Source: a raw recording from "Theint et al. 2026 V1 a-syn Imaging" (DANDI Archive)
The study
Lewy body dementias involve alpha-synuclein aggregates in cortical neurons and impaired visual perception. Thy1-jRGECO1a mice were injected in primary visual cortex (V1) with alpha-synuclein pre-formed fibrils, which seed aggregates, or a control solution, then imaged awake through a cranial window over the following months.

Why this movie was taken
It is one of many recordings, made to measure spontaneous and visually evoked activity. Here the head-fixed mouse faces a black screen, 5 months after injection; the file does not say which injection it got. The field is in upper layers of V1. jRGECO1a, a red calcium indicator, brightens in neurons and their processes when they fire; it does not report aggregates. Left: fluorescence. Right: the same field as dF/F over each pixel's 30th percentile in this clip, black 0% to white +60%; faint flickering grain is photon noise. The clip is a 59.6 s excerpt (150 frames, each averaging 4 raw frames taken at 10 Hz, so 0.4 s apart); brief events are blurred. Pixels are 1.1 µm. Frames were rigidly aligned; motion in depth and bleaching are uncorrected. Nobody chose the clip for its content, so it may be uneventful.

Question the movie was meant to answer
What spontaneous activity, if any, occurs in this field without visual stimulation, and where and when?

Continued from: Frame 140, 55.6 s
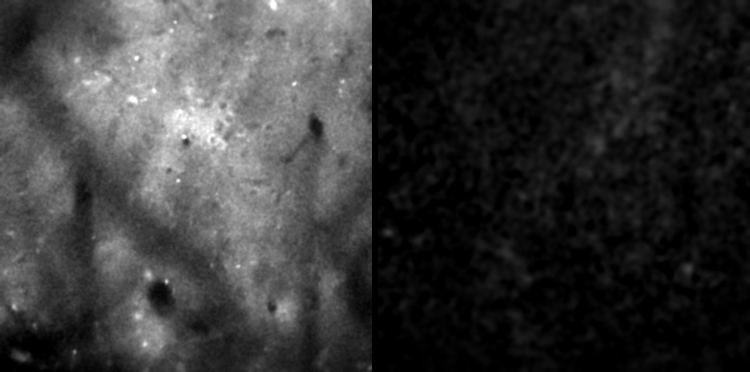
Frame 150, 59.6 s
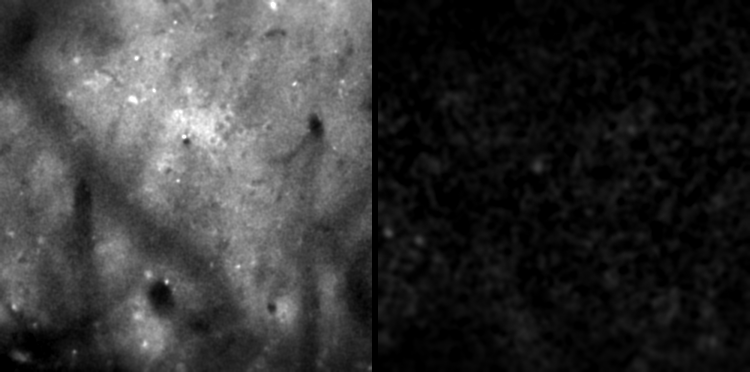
The network ends as it began, mostly quiet, with a few neurons or processes firing singly. The soma on the large lower vessel's upper edge gives the clearest event: it rises at 57.2 s, peaks compactly at 57.6 s at about 24%, also in raw fluorescence, while its surroundings stay dark, and is gone by 58.4 s. A few spikes followed by calcium clearance fit, in keeping with its earlier bursts. A ringed neuron at its group's margin rises weakly at 56.8 s while the neuropil is slightly lifted, so focus may contribute.

A spot below and left of the ringed group appears at 58.8 s, peaks at 59.2 s at about 16% and is fading at 59.6 s, a rise and fall that fits brief firing in a small cell or process. The neuropil's lift at 58.8 s mostly subsides by 59.6 s without a clear cause, and the left-edge pair reappears faintly; it remains tentative.

Over the minute, spontaneous activity was sparse, local and partly recurrent, without a convincing population event. This cannot reveal which injection the mouse received.

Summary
In upper-layer V1, excitatory neurons spike when synaptic drive exceeds threshold; calcium enters, jRGECO1a brightens, and clearance dims it within roughly a second. Here most neurons and the neuropil stayed near baseline while a few cells or processes fired singly, in succession or in small groups. A top-edge structure was active at about 1.2 to 1.6, 16.0, 28.0 and 37.6 s. A small cell beside the diagonal vessel peaked at 16.8, 22.4, 26.8 and 28.8 s, its dendrite lighting up with it in the strong episodes, and rose more weakly at 37.6 to 38.8 and 47.2 s. The soma on the large lower vessel's upper edge was active at 13.2, 17.6, 27.6, 31.6, 54.4, 55.2 and 57.6 s. A structure below that vessel fired strongly at 18.4 to 19.6 s and again at 53.2 s; its peak and the upper-edge soma's at 27.6 and 31.6 s were the largest. A structure right of centre and one at the bottom edge rose together at 18.4, 36.4, about 44 and 50.4 to 51.2 s. The ringed neurons were mostly quiet despite bright resting fluorescence; one rose at 47.6 to 48.0 s and again at 50.0 s. Diffuse lifts of about 5 to 9%, as at 12.0, 27.2, 46.0 and 54.0 s, were uneven, several strongest in the lower left and along the diagonal vessel. Their speed does not rule out neuropil calcium, since this indicator halves its signal in under 0.2 s (PMC6181368); motion in depth and vessel changes could also contribute, and the movie does not separate them.

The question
The movie answers this partly. Spontaneous activity does occur without visual stimulation: sparse, local and recurrent transients, clearest at 1.2 to 1.6, 16.0 to 16.8, 18.8, 22.4, 26.8 to 28.8, 31.6, 53.2 and 57.6 s. They arise mainly in the small cell beside the diagonal vessel, around the large lower vessel and at the top edge. The frame at 28.0 s shows all three sites active with little neuropil lift; 24.0 and 42.4 s show the usual quiet state. The nearest to population events are 26.4 to 28.0 s and 54.0 to 54.8 s, when several structures and the neuropil rose together, but that overlap is only marginally beyond chance and partly depends on sites that follow the field's brightness. Weak events, especially in the left-edge pair and ringed cells, remain uncertain because focus may change. Spike numbers cannot be read, and one minute cannot reveal the injection or show whether this activity is abnormal.

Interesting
1. The small cell's dendrite brightened with its soma at 16.8, 22.4 and 26.8 s and faded from view first. Spikes may have spread back into the dendrite, which then cleared calcium faster, or its weaker signal may simply have reached the noise sooner. I am fairly sure both compartments took part, but not of the order. Faster imaging of both, with a calcium-insensitive label to track focus, would test this.

2. The structures right of centre and at the bottom edge, about 155 µm apart, rose together at least four times, and their traces correlate (about 0.75) with field brightness removed. They may share input, or be parts of one neuron joined outside the plane. I am fairly sure of the pairing but not its cause. A z-stack to trace them and a longer recording of the same field would help.

3. The left-edge pair rose together and the inner spot faded first at 12 and 54 s, yet unlike the clearly firing cells it follows the neuropil's brightness (correlation about 0.6). It could reflect arousal-linked input, or motion in depth that also lifts the neuropil. My confidence is low. Imaging with a calcium-insensitive marker, together with running and pupil size, could separate these.

